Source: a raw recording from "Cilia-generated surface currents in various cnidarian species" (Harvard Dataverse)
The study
Live cnidarians of many groups (including corals, anemones, octocorals, hydrozoans and jellyfish) were filmed with fluorescent beads to trace any water movement along the body surface and examine the possible role of cilia. Usually three specimens or colonies per species; no treatments or controls are recorded.

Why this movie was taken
It is one recording of the species survey, Anthopleura elegantissima specimen #1 of three, a solitary sea anemone polyp with tentacles around an oral disc. A concentrated suspension of 63-75 µm beads was applied at an unrecorded time. Single-view magnified colour video under red fluorescence lighting: beads are bright dots, clumps or clouds, and discs when out of focus; glow enlarges them. Tissue tint depends on lighting; no tissue stain is recorded and cilia are not labelled. The round black border is the edge of the optics. Orientation and scale are unknown. The 300 frames are 0.1668 s apart, from 12.0 to 61.9 s of a 262 s video (one frame in 5), an excerpt chosen for a steady view. Beads can also move by sinking, leftover flow or the animal's own movements, and can stick in mucus; whole-view, focus or brightness shifts may come from the camera or operator.

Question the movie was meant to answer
Do beads move relative to the animal's surface, and if so where, in which direction and how steadily?

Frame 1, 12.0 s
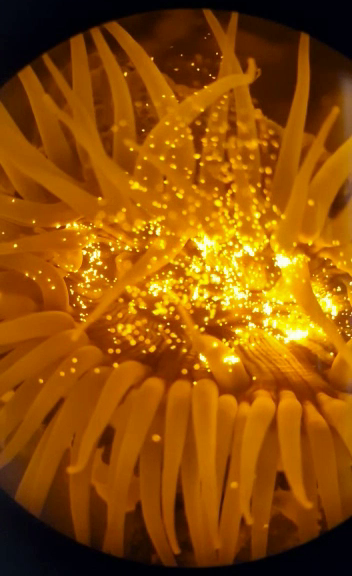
The polyp is open and expanded, its hollow tentacles held out around the oral disc by fluid in the gastrovascular cavity, with muscle in the body wall working against that pressure. Most tentacles are long and smooth, and only a few bend across the disc or curl at the tip, so the animal has not closed up over the beads. Fine radial lines on the exposed disc probably mark where the internal mesenteries attach beneath it. The mouth should lie within the disc but cannot be picked out under the beads.

In other anemones, ciliated epidermal cells move water and mucus over the disc and tentacles, carrying particles to the mouth or outward for shedding; ciliated grooves at the mouth drive water into the gut. The beads test whether this species produces such surface transport, and with what direction and steadiness.

The beads are already heavily loaded on the disc, in dense clumps perhaps held by mucus, while separate beads spread across the tentacles on one side and few lie on the opposite ones. This uneven load may simply reflect where the suspension was delivered. Some separate beads may still be in the water, and one frame cannot distinguish ciliary transport from sinking, leftover flow or sticking.

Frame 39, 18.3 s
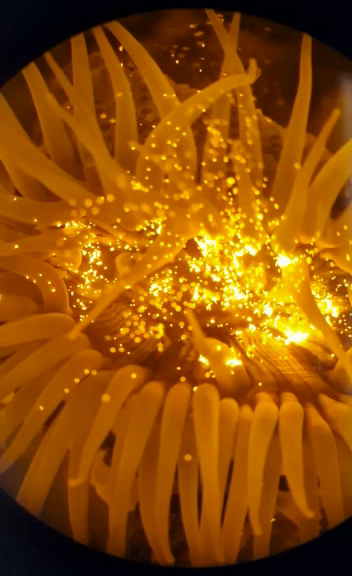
The animal holds its posture while a coherent stream of water crosses its oral disc, so this interval separates carried beads from stuck ones. Over the near disc, slightly blurred beads travel side by side from one edge of the crown to the opposite edge. At that downstream edge beads pass outward among the side tentacles, and others rise tipward over the far tentacles. Beneath them the brightest clumps barely shift, and beads on the raised, arching far tentacle keep their places on it, so mucus or simple contact probably holds them.

Two out-of-focus beads over the near tentacles move steadily and almost opposite to the disc stream, obliquely toward the tentacle bases. They cross from one tentacle to the next, so they are probably suspended. Opposed layers would fit a circulation cell above the disc. In black corals, epidermal cilia stir such vortices [PMC13319206], but leftover circulation could do so here.

A few sharper beads creep away from the disc over near tentacles that hardly move, by outward transport or by sliding. The still tentacles do not suggest active feeding.

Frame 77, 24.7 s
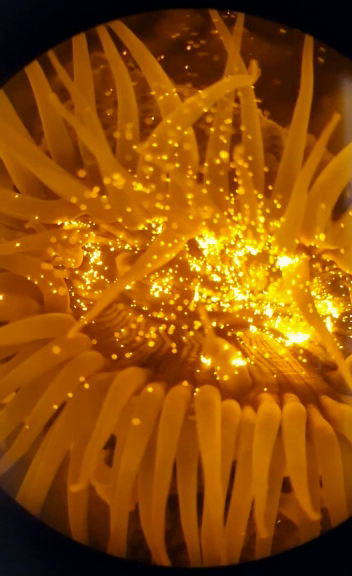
The stream keeps carrying loose beads across the near disc in one direction, while most of the captured load stays put beneath it. Blurred beads over the near disc run along the tentacle ring toward the downstream edge, where others continue outward among the side tentacles. Above the near tentacles, the two blurred beads hold their oblique course against that stream and do not slow, so water at different heights moves in nearly opposite directions. A pulse of leftover flow should be fading, though this interval is short.

Over the far tentacles, a large bright bead or clump moves slowly and steadily tipward, with blurred beads beside it. Sharper beads also creep along the near tentacles toward the tips. Outward ciliary transport, which in other anemones clears particles, would fit these paths, but a current clear of the surface or sliding downslope would too.

The brightest disc clumps and the beads on the arching tentacle hold their places. The tentacles make only slight adjustments, too small to drive these steady, opposing movements.

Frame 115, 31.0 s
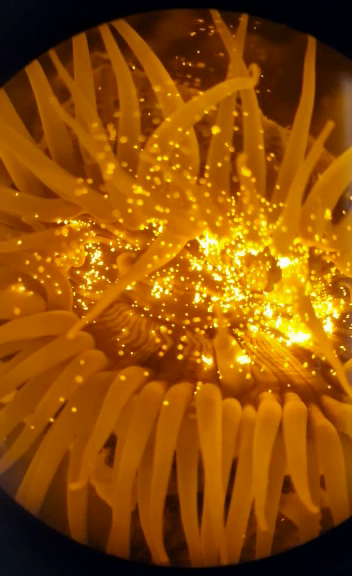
The disc stream now splits at its downstream end and draws beads in at the other. Loose beads cross the near disc, then some rise outward among the downstream side tentacles while others slant over the radially lined disc toward its margin. On the upstream side, blurred beads over the tentacles turn and begin to move inward toward the disc. This through-flow, in on one side and out on the other, fits a large circulation over the crown better than purely outward ciliary beating, although cilia could help drive it.

The large far bead moves evenly tipward. The blurred beads over the near tentacles run against the disc stream, two to three times faster than the far bead and without slowing, so a separate overhead flow is likely. Sharper beads still creep outward along the near tentacles. Beads on the arching tentacle and the main disc clumps stay put.

A small tentacle on the near disc gradually leans sideways, and a clump beside its base shifts slightly with it, probably through muscular bending. No bead is visibly carried to a mouth.

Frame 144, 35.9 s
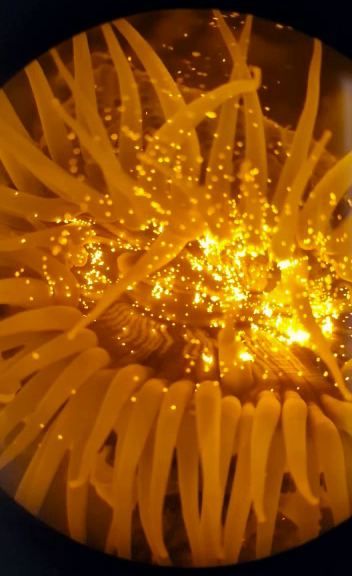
The upstream half of the near disc is running out of loose beads, because the stream carries them away faster than new ones arrive. Far fewer beads are in motion there than at the start, but those that remain travel no more slowly, so supply is failing before the flow does. The radial lines stand out as the disc clears. Blurred beads still come inward over the upstream tentacles, and outflow among the downstream side tentacles is brisk.

The large bright far bead or clump keeps moving away from the disc, but crosses the open gap between far tentacles and slows by about a quarter. It is therefore carried by water around the tentacles, which cilia or leftover circulation could drive. It changes from rounded to flattened in outline, probably because an irregular clump is turning. Separate beads over the near tentacles continue toward the tips. The main clumps and the beads on the arching tentacle hold their places.

The small near-disc tentacle looks shorter and broader, probably through muscular shortening or tilting, and a downstream side tentacle also changes posture. There is no coordinated bending toward a mouth.

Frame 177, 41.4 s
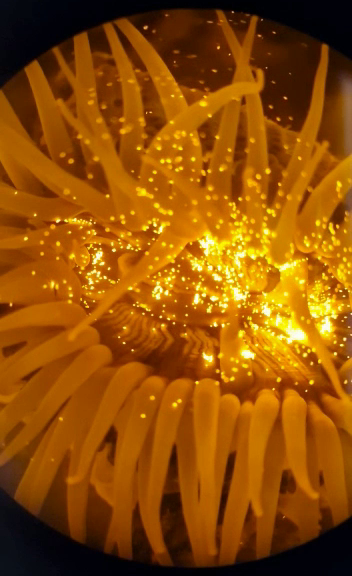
The near disc is now almost clear of loose beads on its upstream half, while its clumps remain. The last travelling beads pass the small disc tentacle and slant over the radial lines toward the downstream margin, still at an undiminished pace. Others move outward among the downstream side tentacles, and some still drift inward over the upstream crown.

Over the near tentacles, two beads move tipward on nearly parallel slanting paths, crossing from one tentacle toward the next; they are probably suspended, and sliding along a single tentacle fits them poorly. On a neighbouring tentacle, one bead advances until it almost meets another that barely moves. The slower bead may be held by mucus or contact, although the two could lie at different heights. Cilia or leftover circulation could drive this water.

The large far bead passes across the arching tentacle at about half its earlier pace, its outline still varying as a turning clump's would. The small disc tentacle looks longer again, a side tentacle broadens as it bends or tilts, and a tall far tentacle leans outward. These adjustments show no coordinated feeding response.

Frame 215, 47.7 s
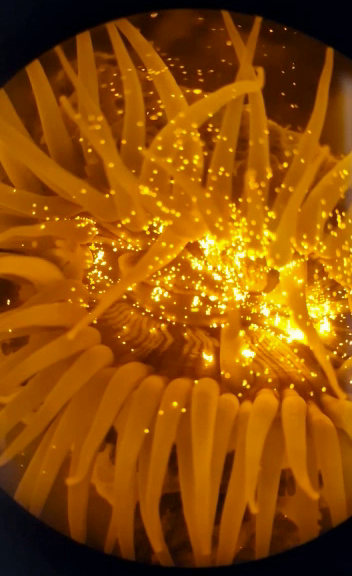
The most active part of the polyp is now a group of upstream side tentacles. One broad tentacle narrows and arches, opening a gap beside it, while a neighbour at the disc margin becomes shorter and creased, and its rounded tip is partly hidden. Local longitudinal muscle is probably shortening and bending them, displacing fluid inside. Many beads on or near them move toward the disc and some move outward, so these shifts could come from the moving tentacles or the water they displace, and cannot be credited to cilia. No whole-animal withdrawal or coordinated feeding accompanies them.

A few of these beads continue onto the near disc and cross it the same way as the earlier stream, so that flow persists. Beads still leave over the downstream margin and side tentacles. Over the near tentacles, the bead that had almost met a stationary one has slipped past it without dragging it along, which supports one captured bead and one free or loosely held. Blurred beads over the far tentacles drift obliquely across several of them, with the disc stream's sense, as suspended beads would. The main disc clumps stay anchored.

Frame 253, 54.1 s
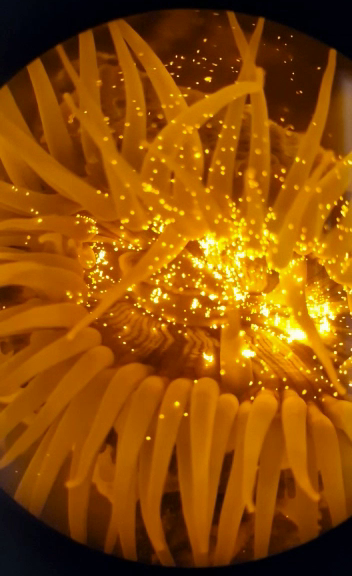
Outward transport now also shows on the upstream side of the crown. Two beads over a steady side tentacle travel side by side away from the disc, closing on another bead that hardly moves. This fits cilia beating tipward or a thin outward current, with that third bead held by mucus or contact. Beads also keep leaving over the downstream margin and side tentacles, more slowly than before. Over the near tentacles, two beads creep tipward past one fixed bead. The large far bead still gains some distance from the disc but swings sideways, joining blurred beads that cross the far tentacles in the disc stream's sense. Water movement over the crown therefore combines outflow with a crossing current, and leftover circulation remains possible.

The active side tentacles are partly reversing their bend. The arched tentacle lowers and broadens, closing the gap beside it, probably as muscle relaxes and internal fluid refills it. At the disc margin, a rounded, beaded tip comes back into view beside small folded projections, which suggests local repositioning. The main disc clumps stay anchored, with no visible feeding or withdrawal.

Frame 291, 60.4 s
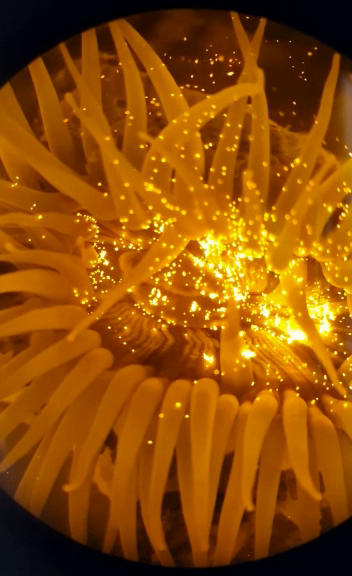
Outward transport persists over the steady upstream side tentacle, and neighbouring beads there again behave differently. One leading bead has almost stalled beside the fixed bead, perhaps caught by mucus or contact, while the trailing one keeps moving away from the disc, its path curving aside as it draws nearly level with them. That curve across the tentacle's axis fits a thin current near the surface better than simple sliding, though cilia remain unproven. Beads still slant over the downstream disc margin, more slowly than in the earlier stream, and beads over the far tentacles keep crossing them in the same sense.

The adjacent active tentacles keep changing posture. A small hooked one loses its fold and is partly hidden, and a gap reopens below the arched tentacle, probably through local muscle action. A bead among them moves inward, toward the disc. A moving tentacle or the water it displaces could explain that, so it is weak evidence for reversed ciliary flow.

Over the near tentacles, two beads still creep tipward past a fixed one. The main disc clumps stay anchored, without coordinated feeding or withdrawal.

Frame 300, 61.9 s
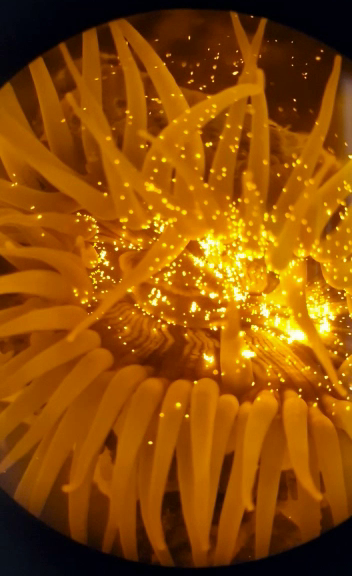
The polyp keeps the same state over these last 1.5 s: it stays expanded, the main disc clumps and the beads on the arching tentacle hold their places, and loose beads still drift over the downstream disc margin and across the far tentacles. Beads over the near tentacles shift too little to confirm further outward travel. Among the active side tentacles, small changes in outline suggest that local muscular adjustment continues, without spreading to the rest of the crown.

Across the excerpt, beads do move relative to the animal, but selectively. Loose beads crossed the near disc in one direction until little was left to carry, and left outward at the downstream side, while beads over the far and near tentacles moved mostly tipward. On the upstream side some came inward. Many stayed fixed, probably by mucus or contact. The shared paths and the crossing of tentacles point to transport by water. Ciliary beating could drive that flow, but leftover circulation and sinking are not excluded. No bead was seen entering a mouth, and no coordinated feeding or withdrawal developed.

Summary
The polyp stays expanded throughout, its hollow tentacles supported by internal fluid under pressure from body-wall muscle. Its surface holds some beads and loses others. From 12.0 to 61.9 s, the brightest disc clumps and many beads on the arching tentacle keep their places, probably held by mucus or contact. Above them, loose beads stream together across the near disc from one side of the crown to the other (strongest 12–36 s), then pass outward over the downstream disc margin and side tentacles. Beads rise tipward over the far tentacles from 12 s and creep tipward over the near ones from about the same time. From about 25 to 48 s, beads also come inward over upstream tentacles. Two blurred beads pass above the near tentacles against the disc stream, the first leaving at about 31 s and the second at about 39 s, showing an opposed flow above. By about 41 s the upstream near disc has little left to carry. Later (from 41 s), beads over the far tentacles cross them sideways. A small disc tentacle leans, shortens and lengthens between 24.7 and 41.4 s, a tall far tentacle leans outward, and upstream side tentacles bend and partly recover from 41.4 s, probably through local muscle action. No bead visibly enters a mouth, and the crown neither feeds in a coordinated way nor withdraws.

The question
Partly answered. Beads do move relative to the animal. On the near disc the direction is one-way, across the disc and out at the opposite edge; no bead was tracked travelling far the other way. Over the far and near tentacles it is mainly tipward, with inward movement on the upstream side (about 25–48 s) and sideways movement over the far tentacles late on. Individual tracks are fairly even: disc beads travel at roughly half the overhead speed, and the second overhead bead does not slow over 27 s. Remaining beads at the downstream margin are slower after about 48 s, so decaying leftover flow is still possible, as is sinking. Opposed layers and inflow balancing outflow suggest a circulation cell over the crown. In black corals, beating cilia create large vortices, with flow typically toward the mouth and then out toward the tentacles [PMC13319206]. Here cilia are not seen, so the movie shows the flow without its cause.

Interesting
1. The near disc clears because loose beads are carried across it, while clumps stay. Moving beads there become few by 36–41 s, yet the last ones are not slower. I am confident of the transport and unsure of its driver. Compare tracked beads over live and cilia-arrested discs, after residual flow has settled.

2. Neighbouring beads on or over one tentacle behave differently: one holds while another passes (47.7, 60.4 s). Patchy mucus or nematocyte adhesion could explain this, as could different heights. I am fairly sure of the contrast and unsure of the mechanism. Mucus staining and depth-resolved tracking would test it.

3. One group of upstream side tentacles bends without any whole-crown response (41.4–61.9 s), and beads beside them move toward the disc. Local bead contact could trigger local muscle, or the movement could be spontaneous. I am confident it is local and unsure of the trigger. Touch single tentacles with beads and compare bead-free controls.

